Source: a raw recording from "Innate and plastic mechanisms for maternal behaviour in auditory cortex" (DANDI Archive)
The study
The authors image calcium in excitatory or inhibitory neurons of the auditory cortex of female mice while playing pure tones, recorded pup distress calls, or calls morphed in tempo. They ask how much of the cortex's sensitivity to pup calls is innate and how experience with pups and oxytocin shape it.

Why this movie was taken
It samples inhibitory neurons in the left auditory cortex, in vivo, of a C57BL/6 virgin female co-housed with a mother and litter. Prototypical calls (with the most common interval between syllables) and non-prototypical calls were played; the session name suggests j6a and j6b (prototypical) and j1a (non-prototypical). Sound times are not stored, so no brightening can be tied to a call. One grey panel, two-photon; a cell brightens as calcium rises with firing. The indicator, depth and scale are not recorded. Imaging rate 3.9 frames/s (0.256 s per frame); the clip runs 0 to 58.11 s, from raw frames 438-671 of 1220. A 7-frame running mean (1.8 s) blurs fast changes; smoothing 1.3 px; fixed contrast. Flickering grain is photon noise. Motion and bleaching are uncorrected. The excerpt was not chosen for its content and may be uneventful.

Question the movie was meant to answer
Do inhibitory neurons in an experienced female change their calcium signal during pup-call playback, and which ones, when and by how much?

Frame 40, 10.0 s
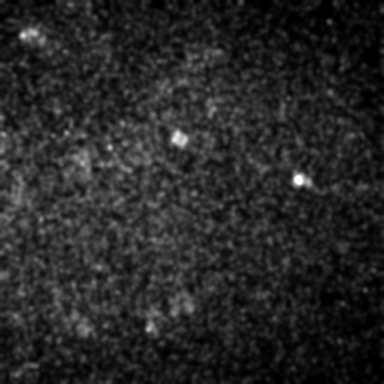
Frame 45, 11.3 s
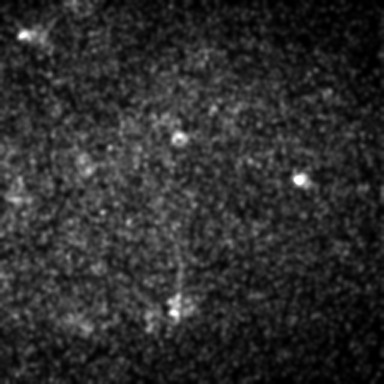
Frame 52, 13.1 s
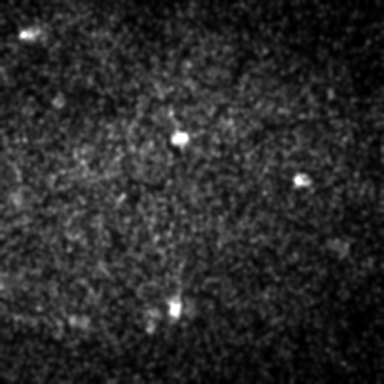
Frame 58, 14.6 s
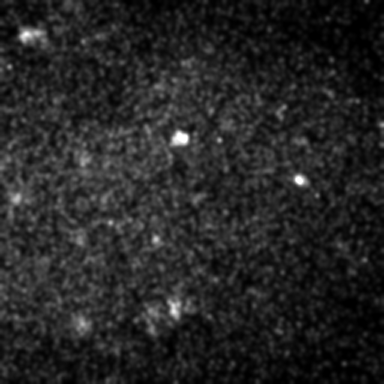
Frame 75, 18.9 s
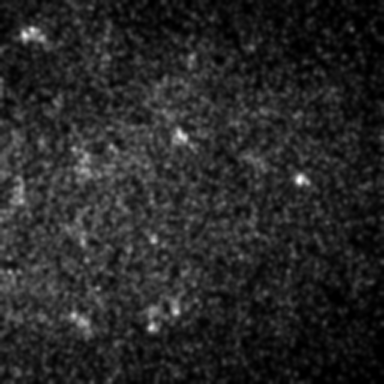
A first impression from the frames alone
One interneuron couples less and less to similar network episodes. The soma rises more than fivefold from its low with the neuropil episode near 11.5 s and nearly fourfold with the one near 25.9 s. It makes only small bumps with those near 38.7 and 50.6 s, although the haze rises are similar (about 10-15%). In between it fires strongly at 31.7 s with little neuropil change. Inference: stimulus-specific adaptation, different call types in different episodes, a change in the cell's excitability, or slow loss of focus after the shift at 20-22 s. For this study, a cell that separates otherwise similar episodes is exactly the kind of selectivity of interest.

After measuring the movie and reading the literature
Interneuron follows network episodes unevenly; trend not shown
One inhibitory neuron in a mouse's auditory cortex brightens strongly with some network-wide episodes and weakly with others; the sizes do not fall in order, but six to eight episodes are too few to exclude a decline, and the cell is quieter after 35 seconds.

Tests that would decide this could not be run: there are no sound times, no measured depth, and only 228 of 1220 frames. With six episodes a true fourfold decline would be missed half the time (power 49%).

The first reader proposed that one interneuron gradually stops following network episodes seen as brightening haze. I registered the movie and measured the cell's rise from the preceding trough at each haze peak.

The contrast is real. The cell rises by 139 and 125 units at 11.8 and 25.9 s, and by 31 and 57 at 38.7 and 50.7 s; the small rises still exceed the 95th percentile of off-cell discs. The haze rises are not all alike: 20% at 11.8 s, about 10% at the other three.

A gradual decline is not shown. Across eight episodes responses run 139, 27, 44, 125, 83, 31, 57, 26 (rho -0.45, p=0.13); per unit of haze rho is +0.19. Four window choices and two masks give no significant trend.

Several results favour the reader. All four large events fall before 35 s and none after (p=0.13). The cell stays lower after 35 s once haze is regressed out (p=0.009, but I chose the cut after seeing the trace), though one of nine other marked cells steps more. It is the only 1 of 11 detected cells in its field with rho at or below -0.45. A late quieter state is therefore a live rival.

In another recording of the same field (image correlation 0.94) the cell is again uneven, with its largest measured response at 20 s. The trend there is not significant, and response per unit haze does not fall (rho +0.40). Its variation is mid-ranked: 4 of 10 other cells vary more here and 5 of 11 there.

I infer loosely coupled, variable participation, at about 50%. Trial-to-trial variability in auditory cortex is established; the nearest paper I opened is PMC12685297, and what remains here is one unaligned putative interneuron. Call selectivity is not excluded: haze steps of 5.3 and 5.1 units go with responses of 125 and 31. Focus loss is less likely: the cell's shape at weak episodes matches that at 26-28 s (r=0.92), and its resting level is not lower late, though a dim neighbour fades and depth is unmeasured.

Display clipping understates the large events. Never-clipped pixels show a smaller contrast (68, 5, 46, 32, 19, 33). The running mean blurs timing but would not create a lasting difference; the excerpting could, by its cut.

The paper could not be opened; the record is silent.

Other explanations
1. A change to a quieter state or lower excitability after about 35 s (a step, not a gradual loss): about 20%. For: residual step 0.93 sd, p=0.009 but post hoc. Against: 1 of the 9 other hand-marked cells has a larger step (right cell, 1.09 sd), so it is not unique; in 476 the haze is nearly absent late, so it cannot test this.
2. Call identity (selectivity): about 15%. For: the session name implies three calls; unequal responses to equal haze. Required test, alignment to sound times, cannot be run. Haze peaks show no significant period (p=0.30; 476 p=0.53), so they are not shown to be sound-driven.
3. Loss of focus: about 8%. For: y offset of about 1.3 px near 23 s; dim neighbour falls from 101 to 71-77; in 476 target and neighbour are anticorrelated (-0.49). Against: large events follow the shift; the cell's shape at the weak episodes matches that at 26-28 s (r=0.92 and 0.92), and its resting level is not lower late (90 at 8-10 s; 115, 105, 90, 107 later). Surround similarity to 8-10 s falls slightly (0.72 to 0.67), noise-limited. Depth was not measured.
4. Stimulus-specific adaptation: about 4%. Against: small at 19 s, large at 26 and 32 s.
5. Bleaching or haze contamination: about 3%. Quarter minima 81, 92, 100, 78; off-cell discs change 11-15 units.

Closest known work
Nearest opened: PMC12685297, mouse auditory cortex two-photon imaging; repeats of one sound activate differing ensembles with high trial-by-trial variability. Same: uneven participation of a cell in shared events. Differs: known tone times, mostly excitatory cells presumed. Left as new: only that one putative interneuron does this, in unaligned data; not a new kind of result.
PMC4641469 (opened): interneuron roles in stimulus-specific adaptation, known tone sequences; measures excitatory responses under optogenetic suppression.
PMC8387235 (opened): auditory cortex pup-call responses in co-housed virgins vary with PVN activity; photometry and single units.
PMC7318612 (opened): axial motion alters apparent correlations in interneuron synapse imaging.
PMC13171287, PMC6450901, PMC7224697 (search results only): differences in population coupling between neurons.

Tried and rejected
Needed and run: order trend, raw and per unit haze, two masks and four windows (not significant in any); off-cell discs; other cells and movies; focus by local shape; step at 35 s (positive but post hoc); power (49% for six episodes; about 98% for 30).
Needed and not possible: alignment to call identity; all 1220 raw frames; measured depth; a second indicator-free channel.
Processing: a 7-frame running mean cannot create the slow contrast but blurs onsets, so lags under 1.8 s are not interpreted. Clipping understates the large events. Using only never-clipped pixels the six responses are 68, 5, 46, 32, 19, 33, so 50.7 s equals 31.7 s there and the contrast is smaller; these are mainly rim pixels. The excerpt is 228 of 1220 frames, so an apparent early-versus-late difference could come from where it was cut. The activity-drawn mask favours large events, but the plain disc agrees.
Corrected from the first draft: that most neighbours vary as much (4 of 10 and 5 of 11 vary more), and that the large 476 response at 20 s is the third episode (third in a check's list, fourth in a check's).
Positive control: the event measure finds the obvious 11.8 and 25.9 s events.

